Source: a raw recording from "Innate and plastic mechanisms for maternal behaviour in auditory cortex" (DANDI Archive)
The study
Virgin female mice can learn to retrieve isolated pups while co-housed with a mother and litter. The authors imaged calcium in excitatory or inhibitory neurons of the auditory cortex while playing pure tones, pup distress calls, and calls morphed to be faster or slower. 'Prototypical' calls have the most common interval between syllables.

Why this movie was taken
It is one of many recordings made at stages of co-housing (naive, first retrieval, +24 h, +48 h), to compare cortical responses over time; it was not chosen for its content. This C57BL/6 virgin was imaged 48 h after first retrieving pups. Prototypical and non-prototypical calls were played (the session name lists j1a, j8a and j3a; j8a is prototypical, the others not), but sound times are not stored. One grey two-photon panel shows a calcium indicator (type not recorded) in excitatory neurons; a cell brightens as calcium rises with firing. The clip is 59.14 s, 232 frames at about 3.9 per second, from raw frames 567-800 of 1220. Each frame is a running mean of 3 (0.8 s), blurring fast events, with slight smoothing and fixed contrast (gamma 0.7). Motion and bleaching are uncorrected; scale is not recorded; orientation may be rotated or mirrored.

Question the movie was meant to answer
Which excitatory neurons, if any, change in brightness during a session of pup-call playback at this stage, and when?

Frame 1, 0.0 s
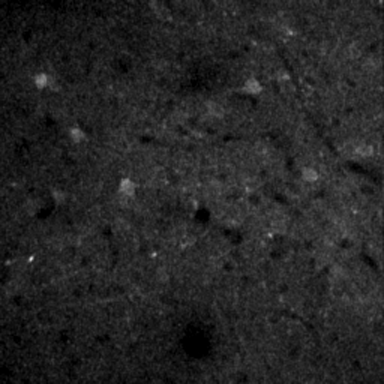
This is a plane of auditory cortex in a virgin female that began retrieving pups two days earlier. Its excitatory neurons receive sound-driven input from the thalamus and from one another, while local inhibition, unlabelled here, generally keeps their firing sparse. When a neuron spikes, voltage-gated channels admit calcium, which the indicator binds; the cell brightens quickly and fades more slowly as calcium is cleared. The recording asks which cells do this while pup calls with typical or altered syllable timing are played. Without sound times, a brightening here cannot be tied to a particular call.

At the outset the population looks mostly quiet. About half a dozen cell bodies stand clearly above the neuropil, the dim mesh of labelled dendrites and axons, and only modestly so. A single frame cannot separate recent firing from strong indicator expression; several look filled through the nucleus, which in other preparations often accompanies high expression, so some may simply be bright at rest. The small bright points are probably dendrites or axonal swellings crossing the plane. The dark round and elongated gaps are probably blood vessels, cut across or lengthwise, with some smaller ones perhaps unlabelled cell bodies. Change over the coming seconds will identify the active neurons.

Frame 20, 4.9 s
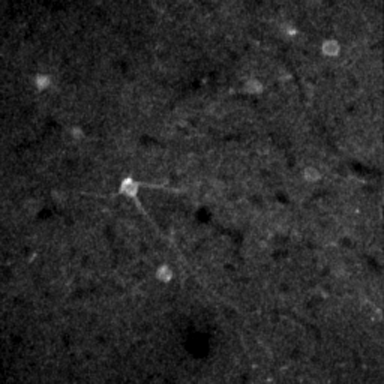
Different excitatory neurons fire at different moments, so activity is sparse and staggered. One near the right edge peaks around 1.5 s and largely fades by 3.3 s, while the bright cell at the far left peaks at about the same time, with short processes showing, and declines more slowly. A ring-shaped cell at upper right is bright by 4.1 s; its dark centre fits indicator excluded from the nucleus.

The strongest event comes last: the left-central neuron, which had faded into the neuropil by 2.6 s, brightens sharply by 4.9 s along with several dendrites. This probably reflects a burst of spikes, with back-propagating action potentials opening calcium channels along the dendrites. Its initial glow was therefore probably the tail of earlier firing, not resting brightness. A previously invisible neuron below it lights up too; shared input, a synaptic connection or coincidence could explain the pairing, and none can be assigned to a call.

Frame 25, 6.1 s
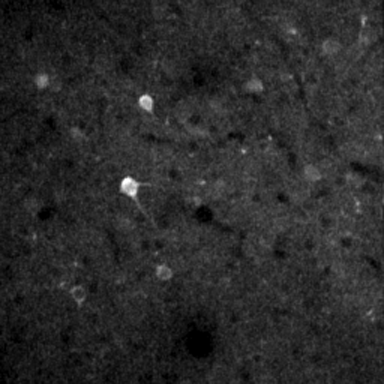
Activity probably passes to other excitatory neurons rather than recruiting the whole field, although the imaged plane shifts at the same time. A neuron above the left-central cell, undetectable at 5.1 s, appears as a faint ring at 5.4 s and climbs steadily to become one of the brightest cells by 6.1 s. It gains brightness several-fold without its outline growing, so repeated spiking is likely, although frame averaging also stretches the rise. A ring-shaped cell at lower left emerges only at about 5.9 s. Meanwhile the upper-right ring cell and the neuron below the left-central one dim, as expected when calcium is cleared after firing ends.

The left-central neuron's dendrites are brightest around 5.1–5.4 s, then fade, farthest parts first, while its soma stays bright. Thin dendrites have more membrane per volume, so pumps generally clear their calcium faster than the soma's. Two oblique vessel profiles near the centre lose about a third to a half of their contrast by 6.1 s while the steep round one holds, so some of the dendritic fading and the lower-left ring cell's arrival may be changes of depth. The staggered onsets argue against one synchronous response here, but not against sound-evoked firing.

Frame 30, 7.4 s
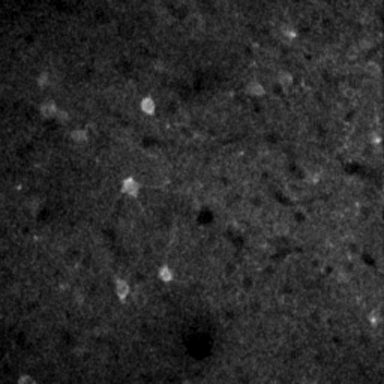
The imaged plane is probably moving through the cortex over this interval, so a cell that appears or fades has not necessarily changed its firing. Vessels carry no indicator, yet their oblique segments shift, vanish or emerge at right and centre, while two round vessel profiles, probably running steeply through the plane, barely change. Somata change outline too: the cell above the left-central neuron goes from teardrop to rounder, and the left-central soma becomes angular as it dims. Calcium clearance may add to that dimming.

The lower-left ring cell disappears as a neighbour emerges from 6.7 s, and cells surface below the far-left one, as expected if different depths are being sampled. The neuron below the left-central cell brightens from 6.9 s, with a faint process by 7.2 s; it may have fired again, but its soma also looks smaller, so a new cross-section is equally possible.

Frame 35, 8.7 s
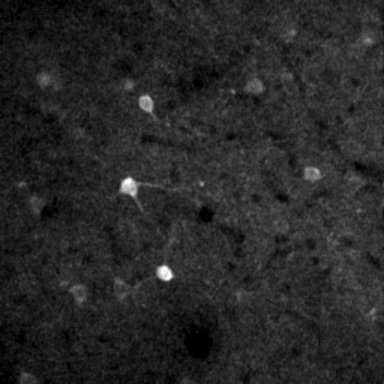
The left-central neuron probably fires again while the imaged plane drifts back toward its earlier depth, so activity and movement overlap. Its soma halves in brightness to a star with radiating dendrites by 7.7–7.9 s, then doubles by 8.4 s, with two long dendrites, while its outline changes by only about a tenth to a sixth. The normally steady triangular cell at upper right dims by about a third at 7.9 s and recovers by 8.4–8.7 s, so a change of depth explains part of this swing. The left-central cell's recovery is larger, which leaves room for a fresh burst.

From about 8.2 s the lower-left ring cell returns as its neighbour fades, and the cells that had surfaced below the far-left one sink away, undoing the earlier exchange. Brain movement in the animal is one possible cause.

The neuron below the left-central one brightens sharply from 8.2 s and sends a thin process toward the fading neighbour. It had kept brightening while the triangular cell dimmed, so firing is likely, although its soma also enlarges slightly. A ring cell emerging on the right is more ambiguous.

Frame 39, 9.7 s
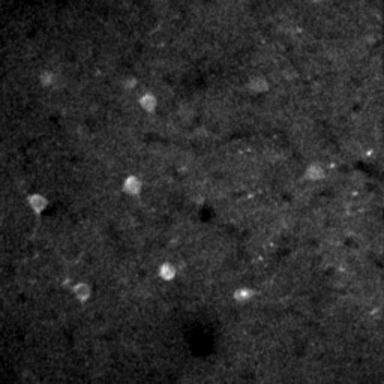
The imaged plane probably keeps moving through the cortex, now cutting a level where different neurons and neurites lie, and the tissue begins to slip sideways at about 9.5 s. The small dark vessel profiles at right fade while the steep round ones persist. The left-central neuron's two dendrites disappear by 9.5 s, and its soma becomes rounder and dimmer. The cell above it loses its process too, and the right-hand ring cell blurs. Such joint change in cells and vessels is hard to explain by calcium alone. The bright points appearing at right by 9.7 s are probably dendrites or axonal swellings entering the plane.

Two neurons emerge. One, right of the lower-central bright cell, shows a soma with a branching process from 9.0 s; the process fades as the soma gains a bright core, so a new cross-section is likely, with added firing possible. The other, beside a vessel at the far left, sharpens abruptly at 9.5 s, with a dark centre and thin process. It is not the far-left cell that was bright at 1.5 s: that cell lies about eight soma widths away and is still faintly visible, so a second neuron has come into view, fired, or both.

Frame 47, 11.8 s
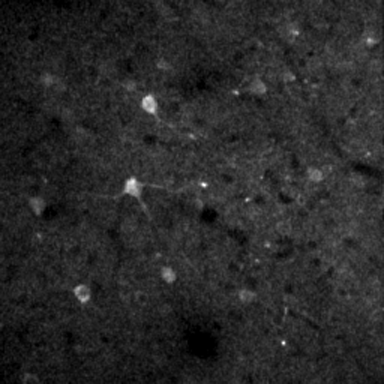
The left-central neuron is the best candidate for real firing here. Its soma dims until about 10.5 s, then brightens, most clearly from 11.5 to 11.8 s, when dendrites on three sides stand out while the nearby vessels barely change. Calcium entering soma and dendrites together would fit a burst of spikes, although a small depth shift could still contribute.

Most earlier changes look more like continued movement of the imaged plane. Vessel segments appear at right and centre by 10.0 s, and the horizontal vessel shrinks to a spot by 11.5 s. The cell above the left-central neuron becomes a bright ring with a long process at that same step, so firing and a new cross-section cannot be separated. The far-left, lower-central and lower-right cells fade, through lost focus, calcium clearance or both.

A bright point above the round central vessel emerges from 10.0 s, before the neuron's rightward dendrite is clear; it may be a neurite cut end-on, and their alignment does not prove a connection.

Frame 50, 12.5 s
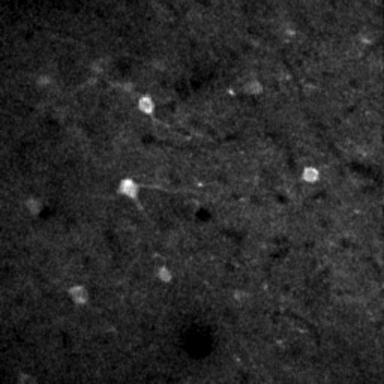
The left-central neuron probably stays active while the tissue slips back sideways, so the burst inferred at 11.8 s still stands. Its soma brightens further to about 12.0 s and holds that level to 12.5 s with its rightward dendrite still visible. Its plumper outline at 12.3 s is mostly motion smear: the whole field slides by about a quarter of a soma width between 11.8 and 12.5 s, and the lower-left ring cell is smeared at the same moment, losing its clear centre. The leftward dendrite fades meanwhile, through smear, clearance or depth.

The horizontal vessel below the upper ring cell lengthens again from a spot, and bright neurite points at right and lower right fade, so some change of depth accompanies the slide.

The right-hand neuron changes most, from a dim blur at 12.0 s to a sharp, bright ring by 12.5 s. It is probably the ring cell seen there before, brought back into focus. Its brightness more than doubles while the steady triangular cell rises by only about a tenth, so firing probably contributes too.

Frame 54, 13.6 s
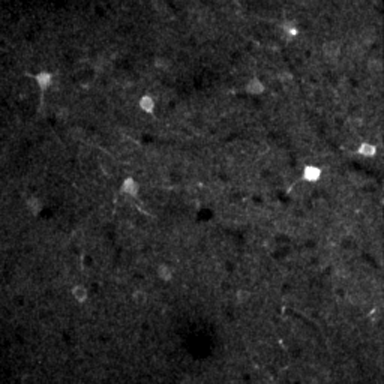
The right-hand neuron now gives the clearest case for firing in this stretch. Between 12.5 and 13.1 s its soma climbs from a ring to the display's maximum while its outline barely grows, and a process toward nearby vessels lights up from 12.8 s. Refocusing alone would hardly brighten an already sharp cell this much, so a burst of spikes probably loaded it with calcium. It stays saturated to 13.6 s, which hides its true peak, any early decay and whether its nucleus is still dim.

Other neurons probably fire in the same second. The star-shaped far-left cell that was bright at 1.5 s roughly triples in brightness from 12.5 to 13.6 s and shows its processes again, and the right-edge cell, also bright at 1.5 s, goes from blur at 13.1 s to a crisp ring by 13.3 s. The triangular cell barely changes after 12.8 s, which argues against depth alone. The tissue is still settling, though: the lower-left cell regains its dark centre as smear ends, and the left-central neuron dims as its rightward dendrite gives way to others below, through clearance, depth or both. The compact point near the top brightens steadily, but could be a neurite or a soma's edge.

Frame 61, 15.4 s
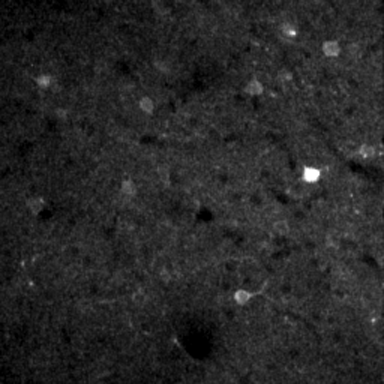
The right-hand neuron keeps its calcium high while most neurons around it fade, which strengthens the case that it fired. Its soma stays at or near the display's ceiling for about two seconds, dips slightly around 14.8 s without showing a clear dark nucleus, then recovers by 15.4 s. Continued spiking or slow calcium clearance could sustain this, and the recovery may reflect more firing or a small depth shift. Its process is lost by about 14.3 s, through clearance, depth or both.

The right-edge neuron dims from 14.1 s while its ring is still sharp, as expected if calcium is being cleared, but its later blurring points to lost focus. The left-central neuron's lower dendrites, the lower-left ring cell and the star-shaped far-left cell's processes fade as vessel profiles change, so depth probably contributes there.

Two neurons rise instead. The upper-right ring cell that was bright near 4.5 s returns gradually to a plateau by 15.1 s. Near the large dark area, the cell first seen around 9.5 s brightens sharply from 14.8 to 15.4 s and shows a process; its outline hardly grows, so firing is the likelier cause.

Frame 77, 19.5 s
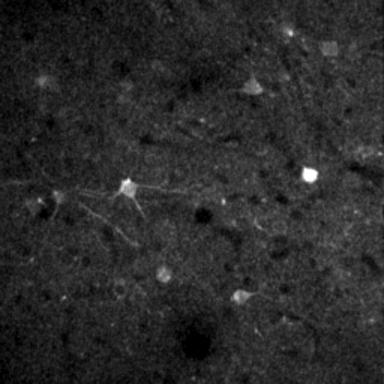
Several excitatory neurons probably fire in two loose groups here. The triangular cell at upper right, steady until now, doubles in brightness from 16.4 to 17.2 s and shows two processes while vessel profiles hold, so a burst is likely; the compact point near the top brightens with it. The right-edge ring cell follows at 17.2–17.7 s and the upper-right ring cell peaks at 17.9 s. Vessels change briefly around 18 s, so the upper-right cell's small rise is less certain. The half-second steps argue against one exactly synchronous event, but not against shared input.

The left-central neuron then probably fires a burst between 18.7 and 19.5 s: its dim soma becomes bright and dendrites light up on several sides. The neuron below it and the cell near the large dark area, which had peaked around 16 s and dimmed, rise over the same step. That fits shared input or connections, but also some change of depth, since a nearby oblique vessel fades and faint rings emerge at lower left. A long oblique neurite and a small cell beside the far-left vessel also appear; whether the neurite belongs to the left-central neuron is unclear.

The right-hand neuron remains saturated, now for over six seconds. One brief burst is a less likely explanation than repeated spiking, although slow clearance or strong expression could help.

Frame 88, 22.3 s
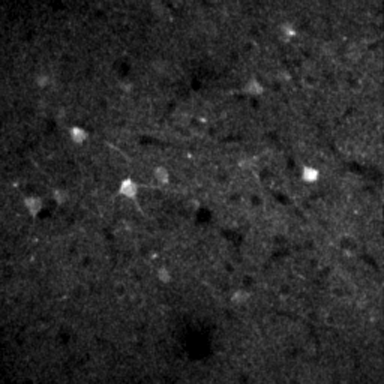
The left-central neuron and the neuron below it first clear calcium together, then part company. Both fade from about 20.3 s to 21.5 s, and the cell near the large dark area fades with them, as expected if firing stops in all three. From 21.8 s only the left-central soma brightens again, by about a fifth by 22.3 s, while the other two keep dimming. This modest rise probably reflects renewed spiking in one cell, and weakens the case for tight coupling between them. The oblique neurite vanishes by 21.0 s and the left-central dendrites shorten, through clearance, depth or both.

A small cell just beside the left-central neuron appears by 21.0 s as a faint ring and brightens to 21.8 s at nearly constant size, so firing is plausible. The upper-left neuron, one of the modest cells of the first seconds, rises faster, from faint at 21.8 s to bright at 22.3 s. Its outline does not grow and most vessel profiles hold, so a burst is likely, although the vessel-side far-left cell and a new neurite surface at the same time and a small depth shift may help. The right-hand neuron dips slightly but stays near the display's ceiling.

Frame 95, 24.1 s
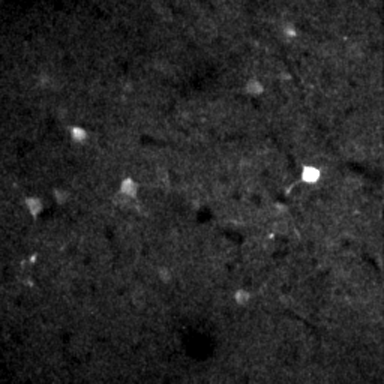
The right-hand neuron probably fires again. Between 22.8 and 23.6 s its slightly mottled, dipping soma climbs back to uniform saturation and a process reaches toward the nearby vessel, although saturation hides how much calcium enters. The cell near the large dark area also brightens over this step and shows a process, while other neurites and a bright point appear below the right-hand neuron and two bright points surface at lower left. The main vessel profiles hold and the steady triangular cell gains only about a tenth, so calcium entry explains more of this than a change of depth, which may still add a little.

The left-central neuron's rightward dendrite lengthens until about 23.0 s, then fades. Its soma peaks near 23.3 s and loses about a third of its brightness by 24.1 s, as expected of clearance, with some lost focus possible. The small cell beside it dims steadily to a faint ring and nearly vanishes without a matching rise nearby, so its brief burst has probably ended. The upper-left neuron reaches its peak around 23.0 s and stays bright as its neighbouring neurite disappears, so sustained calcium is plausible there.

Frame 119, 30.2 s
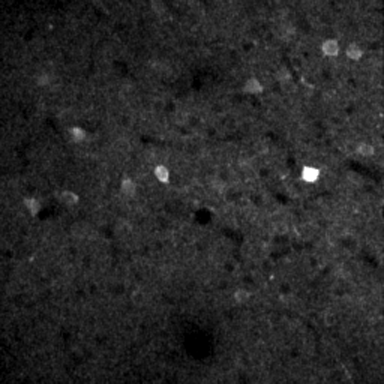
Several excitatory neurons probably fire in turn here, and the right-hand neuron's process gives a rough check on depth. It looks nearly the same at 24.1, 25.1, 28.2 and 29.2 s, suggesting that those frames cut similar levels. The right-edge ring cell, active before at 1.5, 13.8 and 17.7 s, goes from barely detectable to bright with processes by 25.1 s, rises again at 26.4 and 28.7 s, and fades by 30.2 s. It therefore fires in repeated short bursts, each cleared over a second or so.

A second upper-right neuron, just beside the ring cell seen there earlier, brightens at 26.1 s and again at 28.7 s. The upper-left neuron also rises between 28.2 and 28.9 s. Their near coincidence with the right-edge cell fits shared input, though a few matches can arise by chance.

The left-central neuron brightens in between, with long dendrites at 27.1 s, and fades to a dim soma by 30 s, so a burst is likely.

By 30.2 s the small cell beside it becomes a bright ring, and the original upper-right ring cell returns next to its neighbour. Both gain brightness within a second, so firing is plausible, but the right-hand neuron's process has faded again and depth may contribute. That neuron's soma remains saturated and uninformative.

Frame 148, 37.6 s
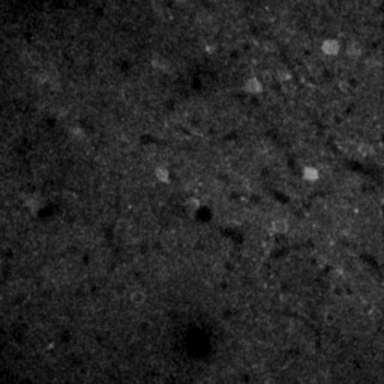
The right-hand neuron finally clears its calcium, so its long saturation was largely activity rather than strong resting expression, which I had left open. It stays at the display's ceiling to about 32.8 s, then declines steadily to a mid-bright soma by 37.6 s with its outline largely preserved, as expected once sustained spiking slows or stops.

Other neurons fire separately. The ring cell near the right edge, which peaked around 25 s, brightens sharply again by 31.5 s with short processes, then fades through 33.8 s as the vessel beside it barely changes. The far-left cell also rises at 31.5 s. The upper-right ring cell dims until 33.8 s, jumps by 35.1 s and falls by 37.6 s, while its neighbour and the triangular cell nearby show no matching rise; that argues against depth alone.

The left-central neuron is lost by 32.8 s, and the small cell beside it dims after 35.1 s. New faint rings and altered vessel profiles suggest that depth contributes to some late fading.

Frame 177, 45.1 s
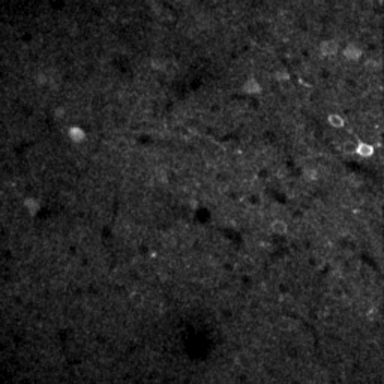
The excitatory population passes through a quiet spell between two bouts of probable firing. The two adjacent upper-right neurons brighten in sequence: the left one doubles between 37.9 and 38.7 s, and the right one, flat until 38.4 s, rises to its peak at 39.4 s with a short process. The triangular cell barely changes, which favours calcium entry over a general shift in depth. The delay of about half a second speaks against one exactly shared trigger, although common input with different thresholds remains possible. Both then dim over several seconds with their outlines largely kept, as expected of clearance. A branched neurite nearby appears from 39.9 s and is clearest at 40.2 s, so it could be a dendritic calcium signal or a brief change of depth.

The right-hand neuron continues its slow decline to a faint soma, supporting prolonged activity before 33 s. By 42.5 s few cells stand out.

Firing then probably resumes: the upper-left neuron rises from 43.8 s, and by 45.1 s two right-edge neurons become sharp rings, one very bright with a process toward the other. The neighbouring vessel and triangular cell change little, so spiking is likely, although refocusing may sharpen the rings. Their shared onset at about 44.5 s fits common input, but does not show a connection or a call response.

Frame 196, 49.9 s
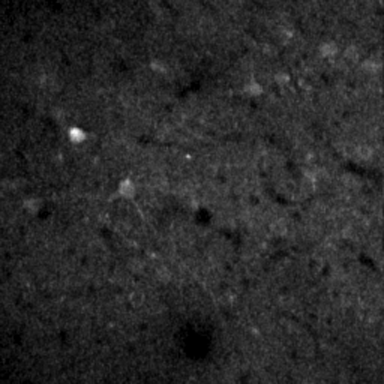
Individual excitatory neurons probably fire on separate schedules. Both right-edge rings dim by 45.8 s, but only the lower one brightens again, by 47.6 s. The small neurite beside the triangular cell looks much the same at 45.1 and 48.4 s, so those frames probably cut similar depths and the upper ring's loss is mostly calcium clearance. The lower cell's second rise without its partner weakens my suggestion of common input. It dims by 49.2 s with that neurite still sharp, as expected when spiking stops.

The two adjacent upper-right neurons, which rose about half a second apart near 39 s, now separate further: the right one has only a small rise at 47.1 s and dims, while the left one brightens by 48.4–48.6 s and is still bright at 49.2 s. The upper-left neuron dips until about 47.6 s, then climbs, probably through renewed firing.

At 49.9 s the left-central neuron returns with dendrites, but the small neurite fades and the right-edge cell blurs, so a depth shift probably contributes.

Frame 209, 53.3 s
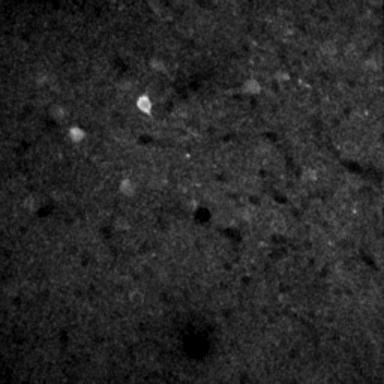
A neuron above the left-central cell, probably the one active around 6 and 12 s, gives a strong case for a spike burst. Its soma goes from undetectable at 49.9 s to a faint ring by 50.9 s and a very bright one by 51.7 s. The ring barely grows over that last step, so calcium entry explains the rise better than refocusing. Its dark centre fits an indicator kept out of the nucleus. Two dendrites are clear at 51.7 s; the downward one fades first, and the rightward one is a fragment by 53.3 s while the soma stays bright. Faster dendritic clearance fits, but nearby vessel profiles also change, so depth may contribute.

The left-central neuron shows dendrites on three sides at 50.4 s, then loses them by 51.7 s and dims. Neurites near the round vessel appear and fade meanwhile, so this too mixes depth with calcium. The downward dendrite passing beside it does not show a connection.

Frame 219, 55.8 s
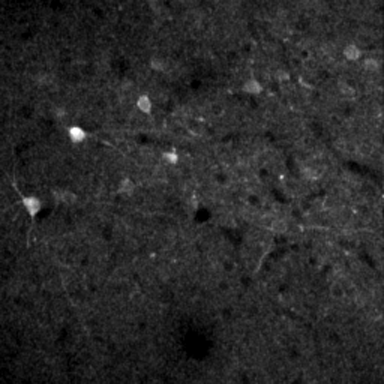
Four or five excitatory neurons probably fire within about half a second as the one above the left-central cell recovers. The upper-left soma, already climbing slowly from 53 s, brightens quickly from about 54.8 s to near the display's ceiling by 55.8 s. A small compact cell right of the left-central neuron emerges at 55.0 s and more than doubles by 55.6 s without its outline growing. The right-hand member of the upper-right pair rises modestly from 55.0 s. The far-left neuron changes fastest, from a blur at 55.3 s to a bright soma with processes above and below by 55.8 s.

Meanwhile the steady triangular cell and the vessels near the centre and at the far left change by no more than about a tenth, so spike-driven calcium entry is likely in these cells. Shared input could bring them together, though overlap by chance is also possible and no call can be assigned. Long neurites surface at right over the same step, either as dendritic calcium signals or through a small depth shift.

The ring of the cell above the left-central neuron dims from 54.5 s with its shape and dark centre kept, as expected of calcium clearance. The left-central cell stays dim, so it does not join this bout.

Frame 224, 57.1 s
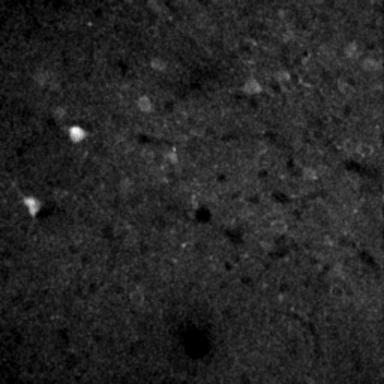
Most of the latest bout's neurons now clear calcium together, with a small drift of the imaged plane on top. The far-left neuron is brightest around 56.1–56.3 s, then loses about a quarter of its brightness by 57.1 s; its processes disappear and its soma narrows to a wedge, so a new cross-section may contribute. The compact cell loses more than half from 55.8 s while the bright point beside it persists, and the neuron above the left-central cell keeps fading smoothly, both as expected of clearance. The upper-left neuron's rightward dendrite is nearly gone by 56.8 s, yet its soma stays bright with almost the same outline, so its calcium remains high and has only begun to fall.

The main vessel profiles hold to within about a tenth to a fifth, so a large change of depth is unlikely. The long neurites at right fade by 56.3–56.6 s, a curved vessel becomes clearer at lower right and faint rings appear near the right edge, which suggests a slight drift. No new neuron clearly fires.

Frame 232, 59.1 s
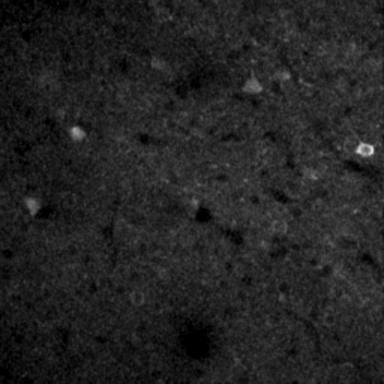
A right-edge excitatory neuron probably fires a burst as the upper-left and far-left cells clear their calcium. The right-edge soma is already a faint ring at 57.1 s, brightens clearly by 57.9–58.1 s and is among the brightest cells by 58.4 s, staying so to the end. Its size barely changes, its dark centre persists and the vessel just below it stays put, so calcium entry explains the rise better than refocusing. It is probably one of the right-edge pair active around 45 s, now without a bright partner.

The upper-left soma dims steadily from 57.3 s with its outline kept, as expected once spiking slows. The far-left cell fades in parallel beside an unchanged vessel, though its lost process could also reflect depth.

The compact cell and the neuron above the left-central one nearly vanish by 58.4 s. A thin vessel emerges below them and the triangular cell sharpens, so drift contributes there. Activity remains sparse and staggered to the end, and cannot be linked to particular calls.

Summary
Excitatory neurons of auditory cortex combine thalamic and local input, while inhibition, unlabelled here, generally keeps their firing sparse; in awake rats under 5% of neurons fire strongly at any instant during a sound (PMC2214813). Spikes admit calcium, which the indicator reports as a fast rise and slower decay. Here a few cells were active at a time. Between about 5.5 and 12.5 s the imaged plane shifted, including a sideways slip of about a third of a soma width near 10 s, so some apparent onsets then were new cross-sections, though the left-central neuron probably fired through it. The right-hand neuron brightened sharply at 12.5–13.1 s, stayed near the display's ceiling to about 32.8 s and had faded by about 42 s. The right-edge cell fired repeatedly in short bursts (1.5, 13.8, 17.7, 25–26, 28.7, 31.5, 45.1, 47.9 and from 57.5 s). The left-central neuron probably fired again near 19 and 27 s, the triangular cell once near 17 s, and the two adjacent upper-right cells in sequence at 38.7 and 39.4 s. The neuron above the left-central cell brightened by 51.7 s, and the upper-left, far-left and compact cells together around 55–56 s.

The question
The movie answers this partly. It shows which cells change and when, but not whether calls caused it, because sound times are missing and there is no naive or pre-retrieval comparison. The most secure events come after about 21 s, when vessels and fine neuropil texture are steadiest. Across 0.0, 19.5, 45.1 and 59.1 s the right-hand neuron goes from modest to saturated to faint; the lower right-edge cell is a bright ring only at 45.1 and 59.1 s; the left-central neuron is modest, then bright, then lost; and the upper-left neuron is brightest at 45.1 s. Onsets cluster slightly, but no more than independent firing could produce. A clip from probably the same field a day earlier, also with calls, shows the left-central neuron active with the same dendrites while the right-hand one stays dim, so which cells are active varies; learning need not be the reason.

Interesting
1. The right-hand neuron holds high calcium for about 20 s, then fades over several seconds, whereas the right-edge cell keeps a dark nucleus and fades in one or two. This could mean sustained firing, or slow calcium handling with high indicator expression. Its centre looks filled at most times but dim at 8–13 s, when the plane was shifting, so its filled look may depend on where the soma is cut. In other mice trained on sounds, about 5% of superficial neurons gave prolonged bursts to the learned sound (PMC7459331). I am sure of the duration, unsure of the cause. Targeted electrical recording during imaging would separate them.

2. Neighbouring cells sometimes brighten close together (44.5 s, or half a second apart near 39 s), then separately (47.6–49.2 s). Intermittent shared input is possible, but confidence is low with so few events. Correlations across the full, depth-corrected session, aligned to sound times, would test it, with paired recordings for direct connections.

3. The plane's largest excursions cluster early. Animal movement could cause this, and in other mice locomotion changes auditory cortical activity, with a net suppression of sound responses (PMC10499203). Movement of the tissue is measured, its cause a guess. A body camera with dye-filled vessels as a depth marker, as used elsewhere (PMC7318612), would separate displacement from changed activity.

